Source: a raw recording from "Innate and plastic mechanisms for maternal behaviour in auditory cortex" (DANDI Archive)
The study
Isolated mouse pups emit ultrasonic distress calls, and virgin females can come to retrieve pups while co-housed with a mother and litter. The authors imaged calcium in excitatory or inhibitory neurons of female auditory cortex while playing tones, pup calls and tempo-morphed calls, asking what is innate and what depends on experience and oxytocin.

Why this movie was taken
It is one of many recordings comparing stages (naive baseline, first retrieval, 24 h later) and sound sets. This C57BL/6 virgin was tested for retrieval every 12 h and is imaged here 24 h after first retrieving. Prototypical calls (most common interval between syllables; names in the label: 71b, p26, 61f) were played, but sound times are not stored. One grey panel: in vivo two-photon imaging of a calcium indicator (not named) in inhibitory neurons; brighter means higher calcium, which rises with firing. The clip is raw frames 420-653 of 1220, 232 frames at about 3.9 per s, 0-59.14 s. Three-frame running mean (0.8 s), slight smoothing, fixed contrast, no motion or bleaching correction; possibly rotated or mirrored. Scale not recorded. Clip not chosen for content; it may be uneventful.

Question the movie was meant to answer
Do inhibitory neurons change brightness during the period when prototypical calls are played, and if so which ones and when?

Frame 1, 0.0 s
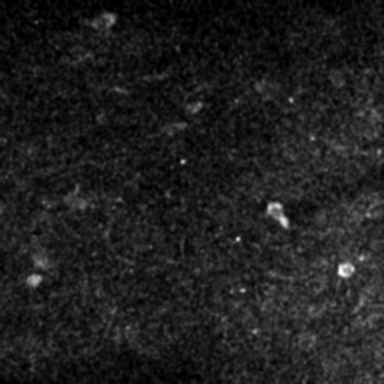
The labelled cells are inhibitory interneurons of auditory cortex, which release GABA onto pyramidal cells and each other and so shape when and how strongly the circuit answers sound. They are a minority of cortical neurons, in keeping with the few labelled somata here among mostly dark, unlabelled tissue. When such a cell fires, calcium enters through voltage-gated channels and the indicator brightens within a fraction of a second, then fades as calcium is pumped out, so single spikes blur into slower transients.

This virgin female began retrieving pups a day ago. The recording asks whether her interneurons respond to calls with typical syllable timing; in other work, maternal experience and oxytocin alter cortical inhibition.

At the start, two cells stand out: a round soma with a bright rim and dimmer centre, as expected if the indicator is kept out of the nucleus, and a similar ring-shaped soma with a bright extension, probably a proximal dendrite. A compact soma on the far side of the field is moderately bright, and several others are faint or out of focus. Small bright points may be neurites crossing the plane. One frame cannot separate firing from high resting calcium or strong indicator expression, so this is only a baseline.

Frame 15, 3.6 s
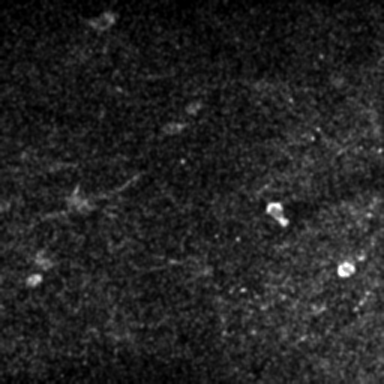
Two interneurons on the same side of the field, the compact cell and a faint multipolar one, brighten together at the end of this interval, which could be the start of a shared burst. The compact soma first loses almost half its signal by about 1.6 s, then roughly doubles by 3.6 s, and a faint neighbour beside it rises too. The multipolar soma, barely above background until about 3.1 s, also brightens by 3.6 s, and thin processes become visible on both sides, one running well away from the cell body. Calcium rising in soma and dendrites together would fit spikes spreading back into the dendrites and opening calcium channels there, although synaptic input could add to it.

A separate thin neurite and a row of bead-like spots near the round soma also become clearer. However, some bright points dim as others appear, and a small shift in depth could bring processes into focus; whether the signals decay like transients will help decide.

The two brightest cells show no clear transient: the one with the proximal dendrite is slightly brighter from 0.5 s onward, and the round one rises only modestly at the end. Without sound times, no call response can be assigned.

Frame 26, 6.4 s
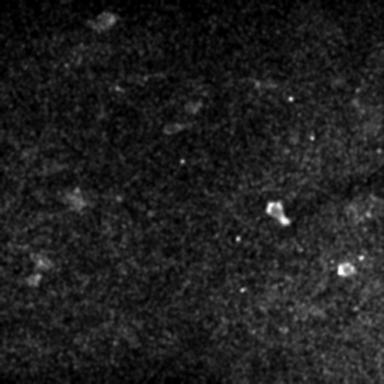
The compact interneuron peaks near 3.8–4.1 s and loses about half its signal over the next second, a time course that fits calcium clearance after a short burst. A faint soma in the upper part of the field, on the round cell's side, does the same slightly later: it emerges at about 4.1 s, peaks near 4.4–4.6 s at more than twice its usual signal and is faint again by about 5.4 s.

The multipolar interneuron declines more slowly. Its processes are still clear at 4.1 s, weaken at 4.6 s and are almost gone by about 5.4 s, while its soma stays brightest until about 5 s and is still above its starting level at 6.4 s. Thin dendrites clear calcium faster than the cell body because of their high surface-to-volume ratio, so this order suits activity.

However, the other thin neurite and the beads near the round soma fade over much the same period. Several cells also change their optical section: the far upper soma loses its dark centre while an elongated one gains a rim, and small points dim near 5 s and then recover. Tissue movement in depth could therefore explain part of these changes.

The two brightest interneurons stay bright without a clear transient, so neither shows a detectable call response here.

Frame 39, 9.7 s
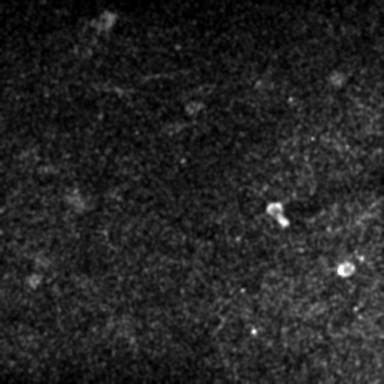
No interneuron shows a convincing calcium transient in this interval. The round soma's dark centre is clear at 8.7 s and partly filled by 9.2 s, but its overall brightness barely changes, so this looks more like a different slice through the nucleus than calcium entry. The cell with the proximal dendrite is slightly brighter near 7.2 s and back to its usual level by 8.2 s, too small a change to separate from refocusing.

The best candidate for activity is the faint upper soma on the round cell's side, which brightened briefly near 4.4 s. It is nearly invisible at 6.4 s, is visible again by about 8.7 s, weakens and then reaches about twice its usual signal by 9.7 s. A second burst would fit. Over the same period, however, the elongated soma loses its outline, its neighbour gains a rim, several small points dim and a new one appears at 9.7 s. Opposite changes in nearby structures favour tissue moving in depth, strengthening the earlier doubt.

The multipolar cell fades further without a second clear brightening.

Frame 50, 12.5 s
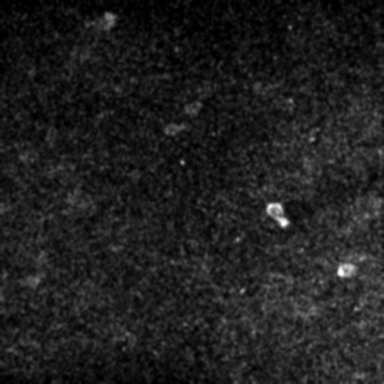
No interneuron shows a clear burst here; the section through the cells probably shifts again, around 10.2–10.8 s. The round soma then reveals a short process curving toward the bright point beside it, so that point is probably part of its own dendrite. At the same time the cell with the proximal dendrite dims, recovering by 11.3 s, while the round soma's dark nucleus starts to fill in. Opposite changes in two neighbours within about half a second fit movement in depth better than coordinated calcium entry.

The faint upper soma that emerged by 9.7 s fades through 10.8 s and is almost lost by 12.5 s. That could be calcium clearing after firing, but the elongated soma regains its outline as it fades, and another faint soma appears only from about 11.3 to 12.0 s, so its earlier rise is weaker evidence for sustained firing. A bright point, possibly a neurite crossing the plane, drops sharply after 10.2 s. A call response remains undetected.

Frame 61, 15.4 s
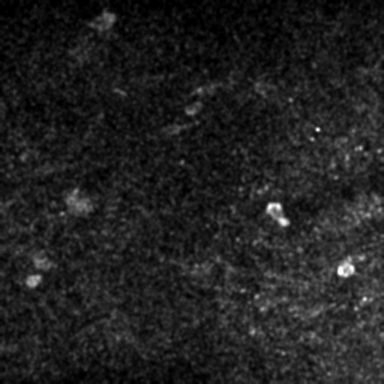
Several interneurons and fine processes brighten together here, the most widespread rise so far, but it still cannot be read as a firing response. The probable multipolar cell shows thin processes on both sides at 13.1 s. Its soma then gains signal through 15.4 s, after the longer process has faded. The compact soma on its side of the field dips around 13.6–13.8 s and recovers to become clearly brighter by 15.4 s, as a faint neighbour emerges beside it from 14.3 s. Such a staggered rise over one to two seconds could be a shared input recruiting inhibition, such as sound or arousal.

However, streaks and points, probably neurites, emerge near the round cell. A long-visible point nearly disappears while another turns on at 14.3 s, the elongated soma blurs into a streak, and the round cell's nucleus and rim are cut differently. Part of the rise is therefore probably movement in depth. The cell with the proximal dendrite stays steady, so any recruitment is not uniform.

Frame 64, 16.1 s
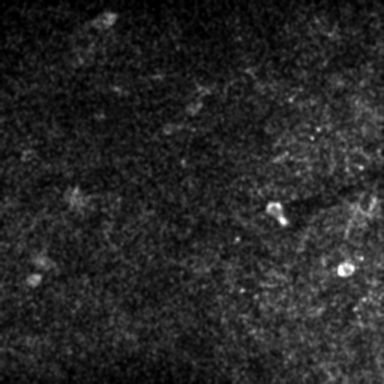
The tissue has probably shifted in depth again, carrying a different set of interneuron processes through the imaging plane. Between 15.6 and 16.1 s, a branching process, probably dendritic, resolves from the diffuse glow above the round cell, and a short neurite appears across the dark band from it. Meanwhile a long-visible bright point dims and a nearby pair of points fades as another appears. Such exchange within half a second fits a new optical section better than firing. The surrounding neuropil also brightens, which could include calcium in fine dendrites and axons. The dark band beside the cell with the proximal dendrite stands out more clearly and is probably an unlabelled blood vessel.

The probable multipolar soma dims and narrows, and the compact soma loses about a quarter of its signal after 15.6 s. A fall this soon is what calcium clearance after a short burst would give, so it does not count against the shared rise, but it coincides with the change of section and cannot settle the cause. The round cell's nucleus is cut differently, but both brightest somata hold their signal, with no clear transient.

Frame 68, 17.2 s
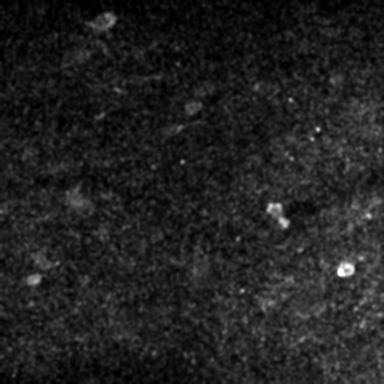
The plane has probably moved again, off the branching dendrite above the round cell and into new sections of other interneurons. That dendrite is sharp until 16.4 s, then fades branch by branch, leaving little more than a bright point by 17.2 s, as expected if the plane now crosses it rather than running along it. The neuropil dims over the same second. Calcium clearing from fine dendrites and axons could contribute, but other cells sharpen meanwhile: the far upper soma regains its dark nucleus and a short process, a faint mid-field soma becomes a ring, and a thin neurite extends beside it.

The cell with the proximal dendrite dims after 16.6 s, mostly in the dendrite, which now looks pinched off from the soma. This could be falling calcium, but a changed section explains the pinching better. The round cell stays bright as its nucleus becomes clearer. No interneuron shows a convincing somatic transient.

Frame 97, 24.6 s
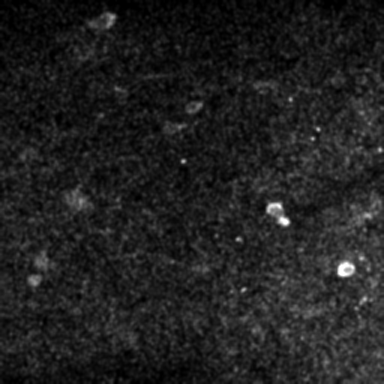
The compact interneuron gives the clearest sign of sustained firing so far. Its soma is weak from 18.4 to 20.2 s, more than doubles by 21.2–21.5 s and stays at about twice its earlier signal until 24.1 s, before losing almost half by 24.6 s. A plateau of some three seconds would fit repeated spiking that keeps refilling the cell with calcium. Its faint neighbour rises more slowly and peaks near 22.8 s.

The multipolar soma rises modestly alongside it from 21.0 s, so shared input is possible, but its peak near 23.3 s is probably not calcium. That flash lasts about one scan, roughly a quarter of a second, with sharp outlines, and the far upper soma loses much of its signal in the same scan. Calcium indicators need longer to fade, with half-decay times near 0.4 s even for fast ones [PMC4846379], so a brief jump in depth explains it better.

The round cell also brightens by about a third at 23.6–24.3 s. Its nucleus fills as it does so and is visible again by 24.6 s, which leaves a burst and a new section both possible. The other bright cell's dendrite rejoins its soma and then narrows again, which suits a section change. No response to calls can be assigned.

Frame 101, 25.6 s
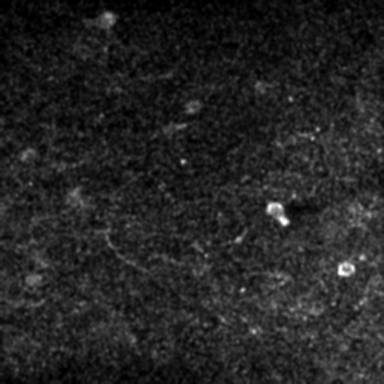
The imaging plane probably moves in depth again, this time to run along several interneuron processes it had been crossing or missing. A long, curved neurite is absent at 24.6 s, emerges by 25.3 s and is clearer at 25.6 s, passing near the diffuse, probable multipolar soma without visibly joining it. Near the cell with the proximal dendrite, a bright point gains a tail from 25.1 s and becomes a short process, supporting the first note's guess that such points are neurites cut across.

Local calcium entry could make dendrites or axons visible, but the somata are recut at the same time. The far upper soma loses its dark nucleus, the elongated one blurs, and the compact one turns broad and diffuse. The round cell's nucleus opens as its rim thins, so its slight dimming need not mean falling calcium. The probable vessel also sharpens, as it did at 16.1 s.

A faint soma at the field's edge brightens, but too little to separate firing from refocusing. No call response is detectable.

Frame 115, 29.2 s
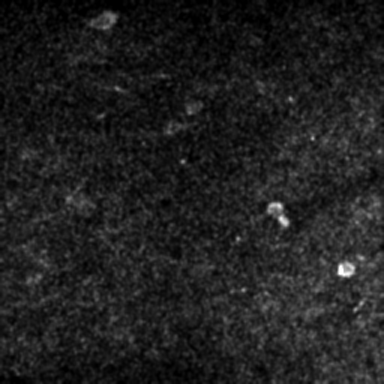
No interneuron shows a clear burst here; the plane probably moves off the processes it was running along and settles into another section. The long curved neurite is already shortened at 26.1 s and lost by 26.9 s, while the short process near the cell with the proximal dendrite shrinks back to a point. Fine processes above the round cell fade by 27.4 s. Calcium clearing from thin neurites could look similar, but a different short neurite in the upper field emerges by about 26.9 s and persists, and the far upper soma regains its dark nucleus by 29.2 s.

The compact soma dims and breaks up after 26.9 s, and the multipolar soma fades after 27.9 s. Their decline is staggered and both lose their outlines, which weakens the idea of a shared input.

The cell with the proximal dendrite dims by 29.2 s as its dendrite pinches off again, so falling calcium is not required. The round cell stays bright while its nucleus partly fills. A call response remains undetected.

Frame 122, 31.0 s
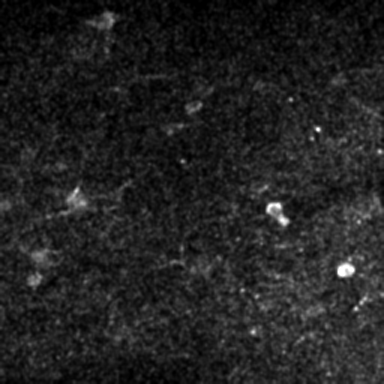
Several interneurons brighten together from about 30.2 s, the broadest rise since 15.4 s, but the tissue probably also returns to a depth imaged before. The multipolar cell regains its angular soma and its thin processes on both sides by 30.5–31.0 s, as at 3.6 s and 13.1 s. The compact soma roughly doubles from a low level alongside it, and its neighbour re-emerges. A fine branching process in mid-field, beads near the round cell and a new bright point also appear, while the far upper soma gains processes as its dark nucleus is lost.

The round cell dims sharply near 30.2 s, for about one scan, as its rim breaks up, then looks brighter and fuller by 31.0 s than at 29.2 s. A loss that brief is far quicker than calcium could clear and refill, so it probably marks a jump in depth. The rise afterwards could include firing, but its nucleus fills as it recovers, so a new section could do the same. The cell with the proximal dendrite also only recovers from a one-scan dip near 29.4 s and then holds.

The multipolar and compact cells also rose together near 15.4 s, so a shared drive, such as sound or arousal, remains possible alongside recurring movement.

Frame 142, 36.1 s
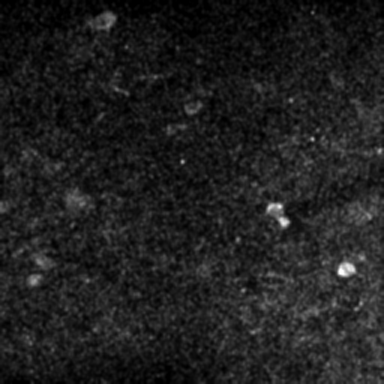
The compact interneuron gives the best hint of firing in this interval, and it does so twice. Its soma is a dim, hollow outline at 31.7 s, more than doubles by 32.3 s, stays bright to 33.5 s and is dim by 34.3 s; it then rises again to a smaller peak near 35.1 s and fades by 36.1 s. Sharp onsets followed by declines over one to two seconds suit bursts and calcium clearance. Its faint neighbour hardly brightens, so the activity would be specific to this cell. However, filling of a hollow outline could also mean the plane moved off its nucleus. A soma at the field's edge rises near 32.3 s and again by 35 s, so a shared drive or shared movement is possible.

The multipolar cell loses its processes by 31.7 s and then flashes near 33.3 s, with a different process visible on one side. Most of that flash lasts about one scan and the far upper soma dims in the same scan, so a jump in depth explains it better than calcium. It is diffuse by 36.1 s.

An elongated profile near the multipolar cell is clearest around 34.8–35.3 s, and the round cell's nucleus reopens, both signs of continuing depth movement. The two brightest cells dim modestly by 36.1 s as their sections change. No call response can be assigned.

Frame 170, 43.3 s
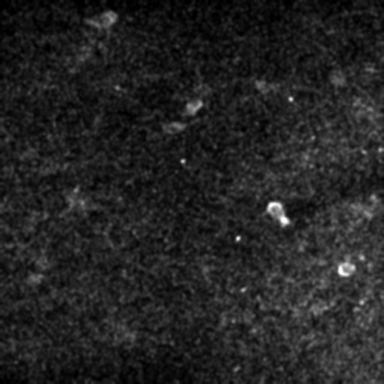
A hollow mid-field interneuron begins to brighten abruptly at the very end of this interval, which may be the start of calcium entry. Its signal stays low and steady until about 43.0 s and nearly doubles by 43.3 s, filling its dark centre. Its elongated neighbour gains a little over the same moment and becomes broader, so a cut off the nucleus is still possible.

Earlier, the round interneuron brightens by about a third between 38.4 and 39.7 s and is back down by 41.0 s, a time course that would fit a short burst and calcium clearance. However, its dark nucleus is open at 37.4 s, fills at the peak and is open again afterwards, so a passing change of section remains at least as likely. The multipolar cell regains fine processes at 39.7 s and a faint soma appears in the lower field, both then weakening, which also suits a brief visit to another depth.

The compact cell stays at its lowest level throughout, so the earlier pairing with the multipolar cell does not recur. The cell with the proximal dendrite holds its signal. No call response can be assigned.

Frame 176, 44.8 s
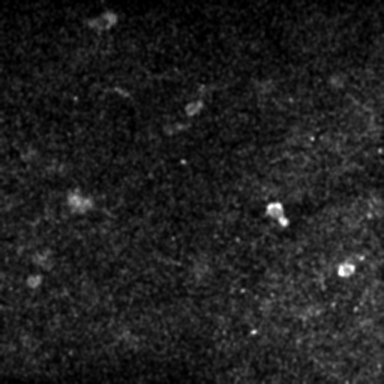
The hollow mid-field interneuron fires, most probably, in the strongest calcium transient of the movie so far. Its soma climbs to more than three times its usual signal by 43.8 s, and a thin process, probably a dendrite, shows beside it at the peak. The signal halves by about 44.4 s and is near baseline by 44.8 s. A rise over about half a second and a decay with a time constant near 0.65 s suit a burst and calcium clearance. The plane has wandered through many depths in the previous 43 s without this soma coming close to such brightness, and the elongated cell beside it gains only modestly, so recutting is a poor explanation for the whole change.

The compact interneuron follows. Its soma is faint until 43.5 s, jumps near 44.0 s and declines over most of the next second, as a shorter burst would, although it also changes from elongated to round.

The multipolar soma flashes near 44.5 s, but that change lasts about one scan and the far upper soma dims in the same scan, so it probably reflects a jump in depth. A curved neurite emerging in the upper field as two long-visible points fade also shows movement. The two brightest cells show no clear transient, and no call response can be assigned.

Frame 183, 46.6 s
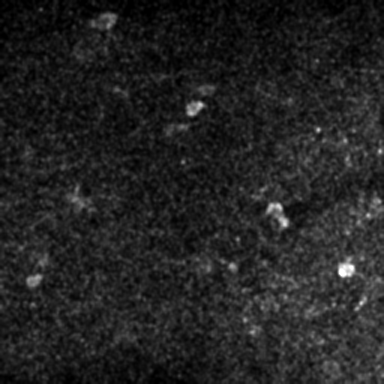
The hollow mid-field interneuron probably fires again. After its signal settles by about 45.6 s, its soma climbs from 46.1 s to about three times its usual brightness at 46.6 s. Two similar rises within three seconds, from a cell that was quiet for the first 43 s, would fit a neuron that has just been recruited.

The tissue also moves in depth during this second rise, so part of it may be focus. Near 46.6 s the cell with the proximal dendrite loses about half its signal for one scan and its outline breaks up, a faint soma emerges beside the hollow cell, a beaded neurite appears near the round cell and a small profile shows in mid-field. Against a purely mechanical cause, the hollow soma did not brighten during earlier one-scan dips of the same cell, near 10.5, 17.4, 29.4 and 35.8 s.

The multipolar soma falls back between 44.8 and 45.3 s, as expected when its brief flash ends rather than when calcium clears. The round cell brightens slightly by 46.6 s as its nucleus, open at 45.3 s, fills, so firing and recutting cannot be separated there. The compact soma recovers modestly. No call response can be assigned.

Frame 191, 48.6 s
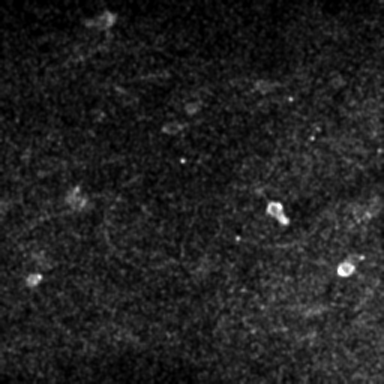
The hollow mid-field interneuron clears its calcium: its signal, still near its peak at 46.9 s, falls smoothly to baseline by about 48 s, with a time constant near 0.6 s like its previous transient, while its ring shape stays recognisable. That completes the best-matched pair of rises and falls so far. Its elongated neighbour gains a rim meanwhile, so some refocusing occurs too.

The compact interneuron then brightens. It is moderate until about 47.9 s, reaches about twice its usual signal at 48.4 s and is slightly dimmer by 48.6 s, which would fit another short burst. The round cell is about a quarter brighter than usual at 47.1–47.9 s and lower by 48.6 s. Its filled nucleus reopens over the same time, so its section changes as well, and a faint arc again links it to its neighbouring point, supporting a shared dendrite.

The plane also leaves the depth it visited near 46.6 s. The small mid-field profile is lost by 47.4 s, the beaded neurite near the round cell fades by 47.9 s, and the cell with the proximal dendrite recovers as its outline closes into a ring, so its gain is probably refocusing. The multipolar cell shows thin processes and turns diffuse. No call response can be assigned.

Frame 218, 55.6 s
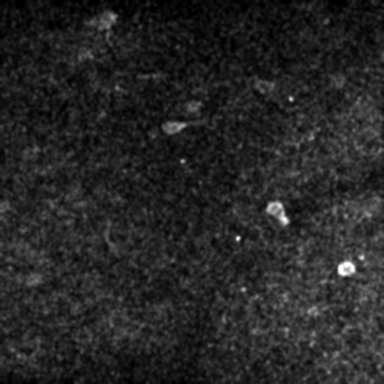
The elongated mid-field interneuron gives the largest calcium transient of the movie so far. Its soma is faint at 49.7 s, begins to brighten at 50.2 s and jumps to four to five times its usual signal by 51.2–51.5 s, with a tapered process, probably a dendrite, lighting up along its length. It then declines over about two seconds. Its dark nucleus is visible again from about 52.2 s while the rim is still more than twice as bright as before, so the extra signal is not simply a section that missed the nucleus. A burst with calcium entering soma and dendrite together, then being cleared, fits best. The cell starts to brighten again by 55.6 s.

The hollow neighbour, which fired near 43.8 and 46.6 s, shows a smaller rise at 50.7 s, just before this jump, and the round cell brightens by about a quarter around 50.4–51.2 s. Shared input is possible, although the round cell's nucleus partly fills at that time.

The compact cell brightens moderately near 52.2 s, then sinks to its lowest level at about 55 s, and the multipolar soma is almost lost over the same period. Either these cells quiet down or the plane leaves them, and a newly visible process below the far upper soma favours the latter. No call response can be assigned.

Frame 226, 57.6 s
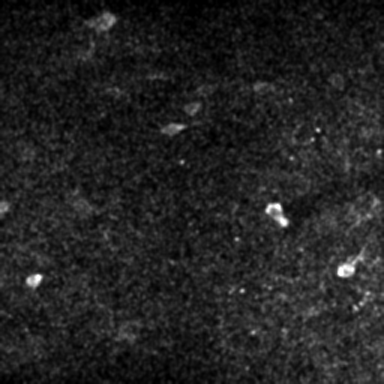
The compact interneuron now shows its largest and clearest calcium rise. Its soma is faint at 55.8 s, brightens steeply at 56.1–56.3 s to almost three times its usual signal, holds that to about 57.1 s and is slightly dimmer by 57.6 s, as a longer burst with slow calcium clearance would produce. Its shape barely changes at the peak and its faint neighbour stays dark. The two brightest somata and the points near them also keep much the same section until 56.8 s, so a whole-field depth shift explains this rise less well. However, a curved neurite on the compact cell's side fades at about the same time, so local movement remains possible.

The elongated cell reaches a second peak near 56.1 s, about three times its usual signal, and then weakens. The two cells could share a drive, but their onsets differ slightly. A soma cut by the field's edge flares near 57.3 s.

A second change, between 56.8 and 57.3 s, is probably depth movement. The round cell's dendrite comes into view, running from the soma through the nearby point and beyond, which strongly supports the earlier guess that the point was part of this cell. A row of beads, probably a varicose neurite, appears as a long-visible point dims. No call response can be assigned.

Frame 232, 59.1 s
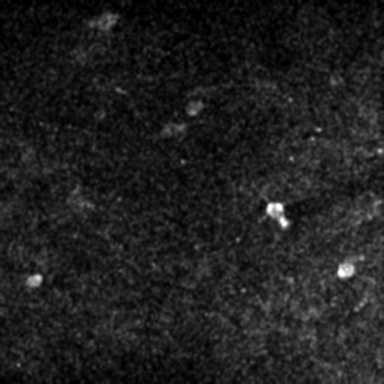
The cell with the proximal dendrite brightens more than at any other time in this clip. Its soma and dendrite both gain about half from 57.6 s, peak near 58.4–58.6 s and are lower by 59.1 s. This could be a calcium transient, since the round cell nearby does not rise with it. However, a thin second process emerges on its other side from 57.9 s, so its section is changing and refocusing remains a serious alternative.

The compact interneuron dims in a way that fits calcium being cleared after a burst. Its soma falls by more than a third between 57.6 and 58.6 s while keeping nearly the same rounded shape, then levels off well above the faint level it had before the burst.

Depth movement continues. The round cell's dendrite shrinks to its familiar point by 58.1 s, and a faint arc links the two again from about 58.4 s. A soma at the field's edge vanishes within about half a second, probably too abruptly for calcium clearance alone. The elongated soma loses its outline by 58.9 s as its neighbour becomes rounder and fuller, so part of its decline is probably recutting.

Overall, the hollow, elongated and compact cells are the best candidates for activity. Without sound times or motion correction, none can be called call-responsive.

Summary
Inhibitory interneurons release GABA to control when and how strongly auditory cortex responds to sound. Their firing admits calcium, which brightens the indicator and fades as calcium is cleared. Over this minute, three interneurons brightened and dimmed as firing would predict. The hollow mid-field cell was quiet for 43 s, then rose to about three times its usual signal at 43.8 and 46.6–46.9 s, fading each time with a time constant near 0.6 s. Its elongated neighbour rose to four to five times at 51.2–51.5 s, together with its dendrite, and again at 56.1 s. The compact cell was active on and off, at 3.8, 15.4, 20.7–24.1, 32.3, 44.0, 48.4 and most strongly 56.3–57.6 s.

Tissue moving in depth changed the picture as well. Processes came and went and nuclei opened and filled, for example at 15.6–17.2, 24.6–26.9 and 46–48 s. The multipolar cell's peaks at 23.3, 33.3 and 44.5 s lasted mostly one scan, too brief for calcium, as the far upper soma dimmed. The round cell and the cell with the proximal dendrite stayed bright, apart from one-scan dips, modest rises in the round cell and a late rise of about half in the other near 58.5 s.

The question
The movie answers this in part. Some inhibitory neurons do change brightness while calls were being played: the hollow cell (43.8, 46.6 and weakly 50.7 s), the elongated cell (51.2 and 56.1 s) and the compact cell (best at 20.7–24.1, 32.3, 44.0 and 56.3 s). These changes are large against the cells' earlier behaviour at many depths, so calcium is the most likely cause, although movement may add to them. It cannot show that calls caused them, because sound times are missing, and the compact cell's rises show no reliable rhythm that would betray a stimulus cycle. The compact cell also varies strongly in another recording of the same field with tempo-morphed calls. The faint upper soma (4.4 s) and the cell with the proximal dendrite (58.5 s) are weaker candidates. With no naive recording of this mouse here, the movie says nothing about call selectivity or the effect of retrieval experience.

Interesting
1. The hollow and elongated cells lie side by side yet peak at different times, and both are silent for most of the minute. They could receive different inputs, or a change of state after 43 s could have recruited them in turn. Confidence is moderate that the rises are calcium and low on their cause. Repeated trials with sound and pupil tracking would test it.

2. The round cell and the cell with the proximal dendrite stay bright for the whole minute. They could fire tonically, buffer calcium differently or simply express more indicator. The persistence is clear, but its cause is not. Targeted electrical recording and subtype labelling would separate these.

3. Very short flashes and dips mark jumps of the imaging plane, and similar sections recur, as near 15–16 and 47 s. In awake mice the brain can shift axially with locomotion, breathing or licking [PMC7318612]; posture, arousal or sound-evoked startle could also contribute here. Confidence is moderate for the movement and low for its source. A calcium-insensitive marker or volumetric imaging, with body and sound tracking, would test it.

